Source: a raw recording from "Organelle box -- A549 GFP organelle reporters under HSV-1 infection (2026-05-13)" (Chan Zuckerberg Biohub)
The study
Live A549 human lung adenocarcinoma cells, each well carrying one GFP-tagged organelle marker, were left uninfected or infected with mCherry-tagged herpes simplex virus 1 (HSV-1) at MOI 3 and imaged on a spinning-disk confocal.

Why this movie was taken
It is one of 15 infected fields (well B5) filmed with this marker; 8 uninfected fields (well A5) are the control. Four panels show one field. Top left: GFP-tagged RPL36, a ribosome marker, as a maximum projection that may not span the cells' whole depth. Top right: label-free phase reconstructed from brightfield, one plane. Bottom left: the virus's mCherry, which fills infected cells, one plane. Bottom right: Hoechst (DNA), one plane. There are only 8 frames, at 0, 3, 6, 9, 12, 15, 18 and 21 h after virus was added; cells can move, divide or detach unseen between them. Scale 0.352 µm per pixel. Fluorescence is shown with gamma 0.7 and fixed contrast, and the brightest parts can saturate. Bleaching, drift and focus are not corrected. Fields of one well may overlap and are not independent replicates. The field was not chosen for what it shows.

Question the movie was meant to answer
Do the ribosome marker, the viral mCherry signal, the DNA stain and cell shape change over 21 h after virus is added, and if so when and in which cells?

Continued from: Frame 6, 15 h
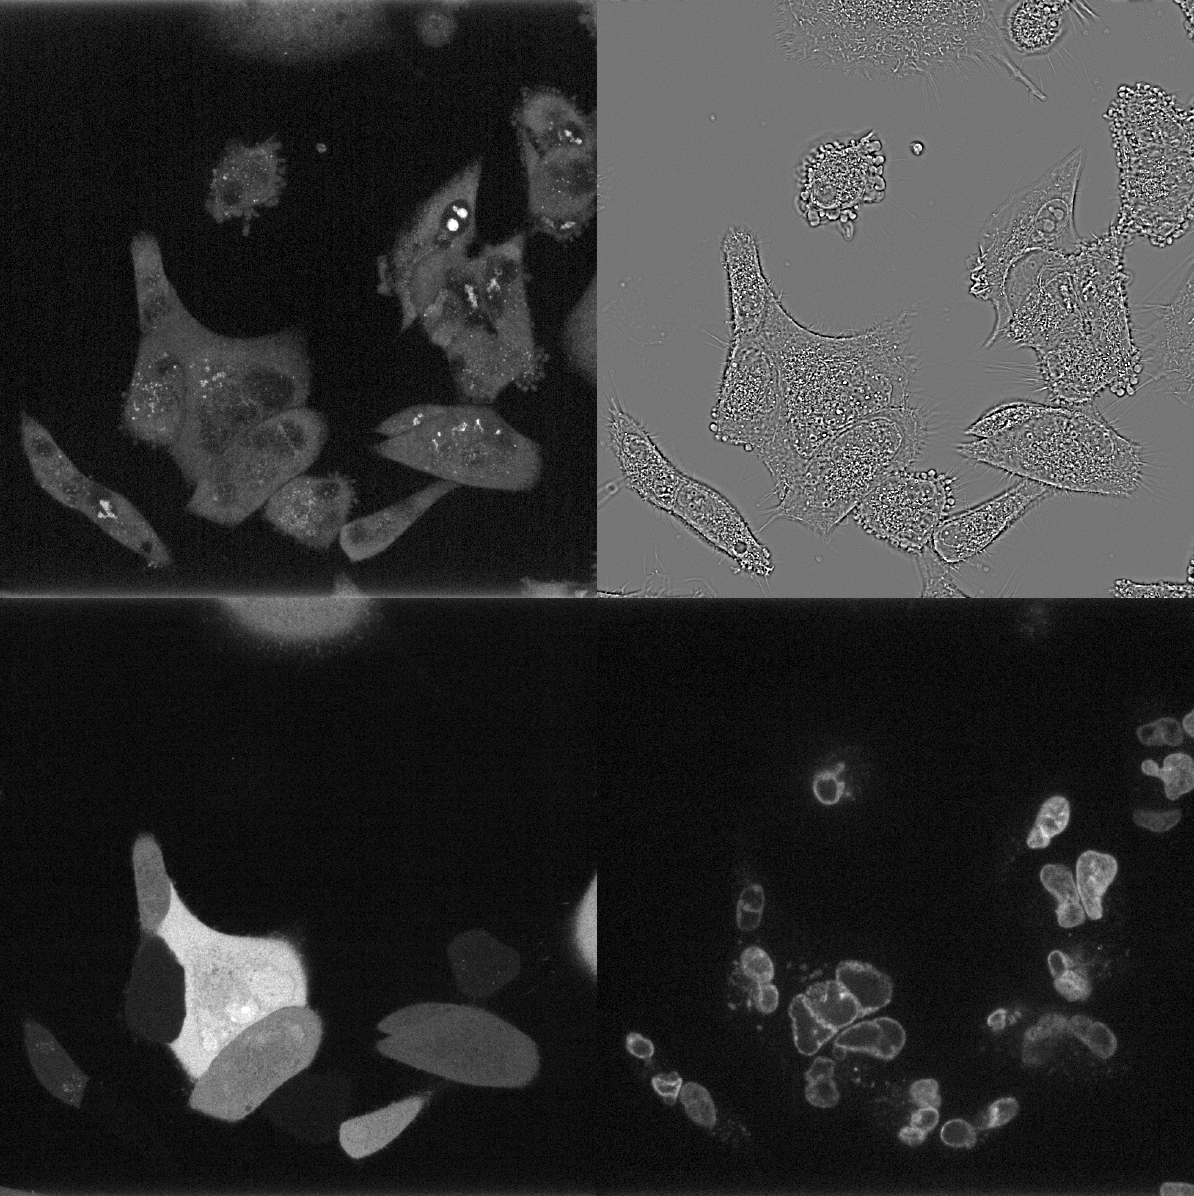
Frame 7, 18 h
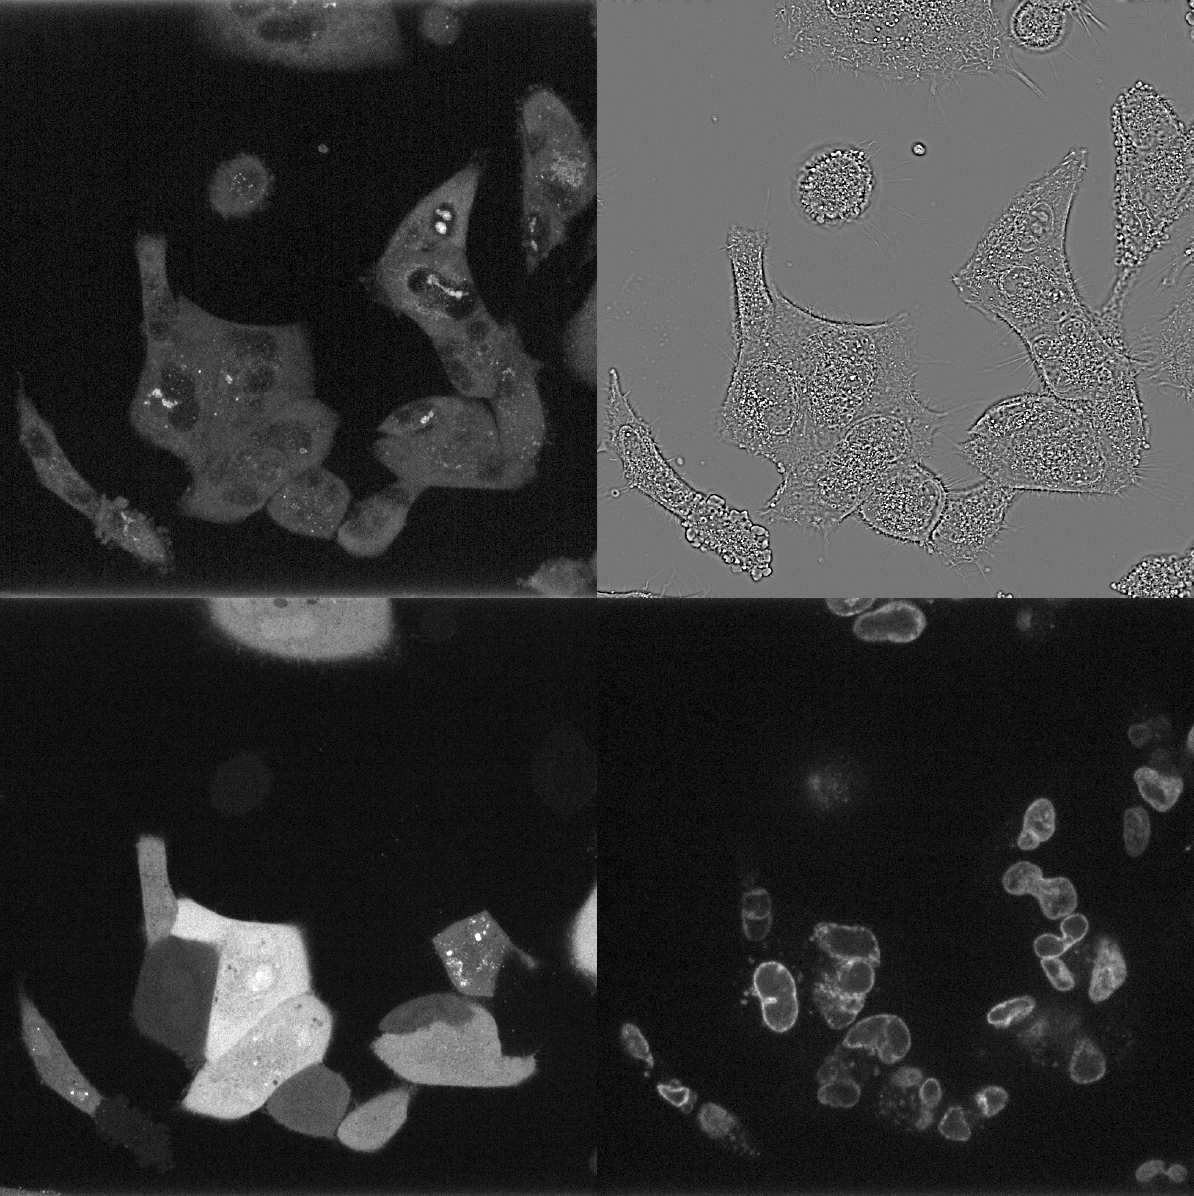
HSV-1 expression now reaches cells that lagged, and host changes follow unevenly. The cell left of the large infected cell goes from barely to clearly mCherry-positive; its nucleus now appears enlarged, with a Hoechst rim and DNA-poor interior. Its bright RPL36 clumps no longer sit within the nucleus as ordinary nucleoli: they gather at an indentation of the nuclear edge, and one appears to lie outside. An expanding replication compartment may have pushed nucleolar remnants aside, though projected cytoplasmic aggregates could look similar. The spindle pair's formerly negative partner becomes faintly positive as its nucleolar signal breaks up and it blebs.

Two adjacent mCherry-negative cells on the right retain bright nucleoli, but the contact line visible between them at 15 h can no longer be seen in phase or RPL36. Fusion, or a flattened contact outside the focal plane, could explain this.

The notched pair now divides sharply into dim and bright mCherry territories. The thin cell has barely changed since 12 h, while its neighbour has overtaken it. Infection can therefore continue to intensify in one cell while reporter signal stalls in the next.

The isolated body has rounded, lost most blebs and become clearly, if faintly, mCherry-positive; its blurred DNA is probably out of focus. Other cells also smooth and form straighter contacts, so blebbing was partly reversible. One brightening cell joins the spindle cell in carrying prominent mCherry puncta.

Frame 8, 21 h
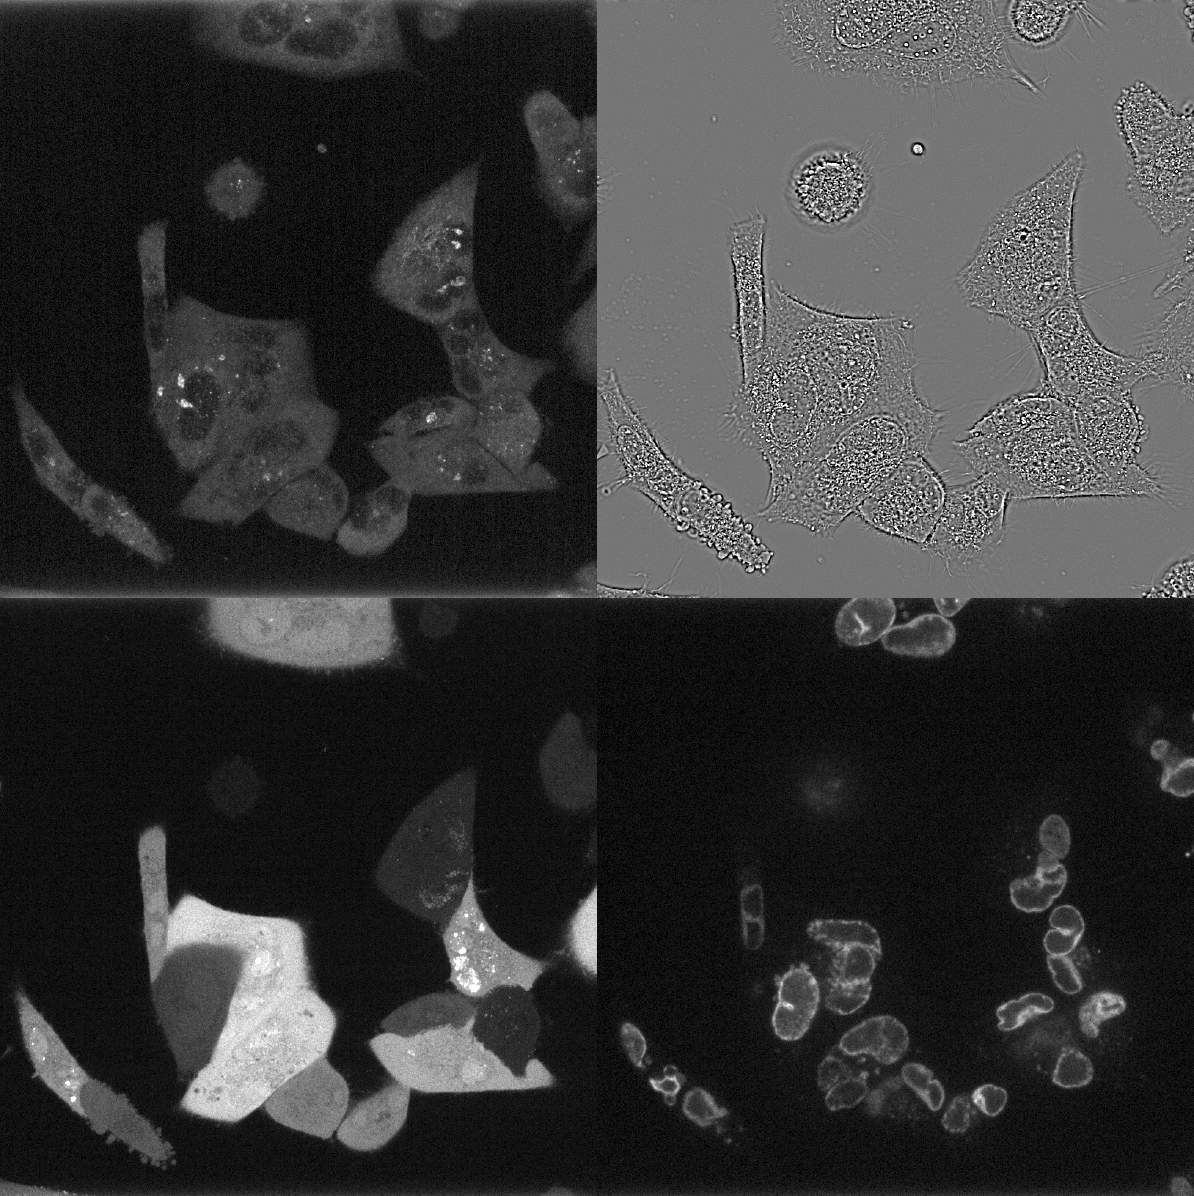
HSV-1 expression now reaches most of the last holdouts. The two right-hand nuclei that kept intact nucleoli now lie in one outline filled with the same faint mCherry throughout. No boundary is seen between them, as at 18 h, so these cells are the field's best candidate for fusion; matched expression with a hidden contact is still possible. Their nucleolar RPL36 shrinks or breaks into fragments beside a coarse meshwork like that in the large cell at 9 h, and the lower nucleus hollows to a Hoechst rim. Here nucleolar disruption accompanies very low reporter signal, so mCherry level is a poor clock for host damage. In the cell left of the large infected cell, the RPL36 clumps gathered at the nuclear indentation at 18 h have separated, some now lying at or beyond the Hoechst rim.

The punctate cell brightens and its mCherry puncta enlarge, while finer puncta appear in two neighbours. Some overlap RPL36 foci, so shared lysosomal or autofluorescent material is possible. The spindle partner brightens, but the isolated rounded body stays faint, without a nucleus in focus, and its fate is unresolved. The thin cell of the notched pair still has a sharp mCherry boundary, so its contents remain separate from its brighter neighbour's. Strong positives retain mCherry and stay attached, arguing against widespread lysis by 21 h.

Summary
A549 cells distribute RPL36 between cytoplasmic ribosomes and the nucleoli where subunits assemble, and HSV-1 must use those ribosomes while remodelling the nucleus. At 0 to 3 h the cells cycled and kept nucleoli bright against dark nucleoplasm. By 6 h they had begun retracting, and a very faint mCherry haze filled one large, multinucleate cell with a DNA-poor nucleus. At 9 h that cell expressed mCherry clearly. Others followed at staggered times through 21 h, when nearly every visible cell had at least a faint signal. In expressing cells, Hoechst moved to nuclear rims around hollow interiors, probably as replication compartments expanded. Nucleolar RPL36 then usually fragmented, dispersed, disappeared or, in one cell, gathered at the nuclear edge, while cytoplasmic RPL36 persisted. From 6 to 15 h, cells became spindly, compact or blebbed, and bare substrate widened. Some smoothed again by 18 to 21 h, and strong expressers stayed attached. Two cells that matched at 15 h later separated in mCherry level, so they had not fused; another pair lost its visible boundary by 18 h and shared one faint level at 21 h, a candidate fusion. The fate of an isolated, apparently nested pair of cells is unresolved.

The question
This movie, with the control wells, largely answers yes. mCherry is first detectable at 6 h in one cell, is clear from 9 h and rises cell by cell. It covers about 17% of the cell area at 9 h, 41% at 12 h and nearly all at 21 h. Chromatin margination accompanies it, from a first case at 6 h; two uninfected fields show little such change. In other work HSV-1 likewise marginalizes chromatin (PMC5473834) and disassembles nucleoli (PMC13757682). The large cell's neighbour shows the order best: rimmed chromatin with rod-like nucleoli at 12 h, then loss of the rods by 15 h. Timing varies, and some faint expressers are already disrupted. Shape changes begin before most cells have detectable mCherry. Cell cover falls from about 60% of the field at 0 h to 30% at 21 h, as it also does in two other infected fields, while two uninfected fields fill in to 80 to 87%. Retraction therefore goes with the infected well, though one well per condition cannot exclude a well effect. Cytoplasmic RPL36 dims in both: perinuclear signal falls about 42% here and 26 to 37% in uninfected fields, so much of the loss is probably bleaching and any viral contribution is modest and uncertain. Three-hour gaps limit tracking.

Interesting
1. Some hollow nuclei hold more mCherry than their surrounding cytoplasm while excluding RPL36, in the large cell at 12 and 15 h and in others at 21 h. Free mCherry may diffuse into enlarged, organelle-poor nuclei, or be retained there. I am fairly confident of the pattern, not its cause. Z-stacks, photobleaching recovery and ICP8 staining would test this.

2. Cells at the same nominal dose first show mCherry anywhere from 6 to 21 h, one touching cell stalls while its neighbour more than doubles its signal, and nuclear damage does not scale with mCherry. Onset spread of more than 3 h is known for HSV-1 (PMC5671993), but 15 h is much wider. Genome dose, secondary spread or cell state could explain this. The mismatch is clear, its cause unknown. ICP4 staining, genome counting and blocking secondary spread with neutralizing antibody would separate these.

3. Several cells gain mCherry puncta, from 12 to 15 h in the earliest and most strongly at 18 to 21 h, some coinciding with RPL36 foci or meshwork. These could be lysosomal or autophagic material, aggregates or autofluorescence. I am moderately sure of the overlap, given different projections. Unlabelled infected controls and LAMP1 or LC3 staining would tell.

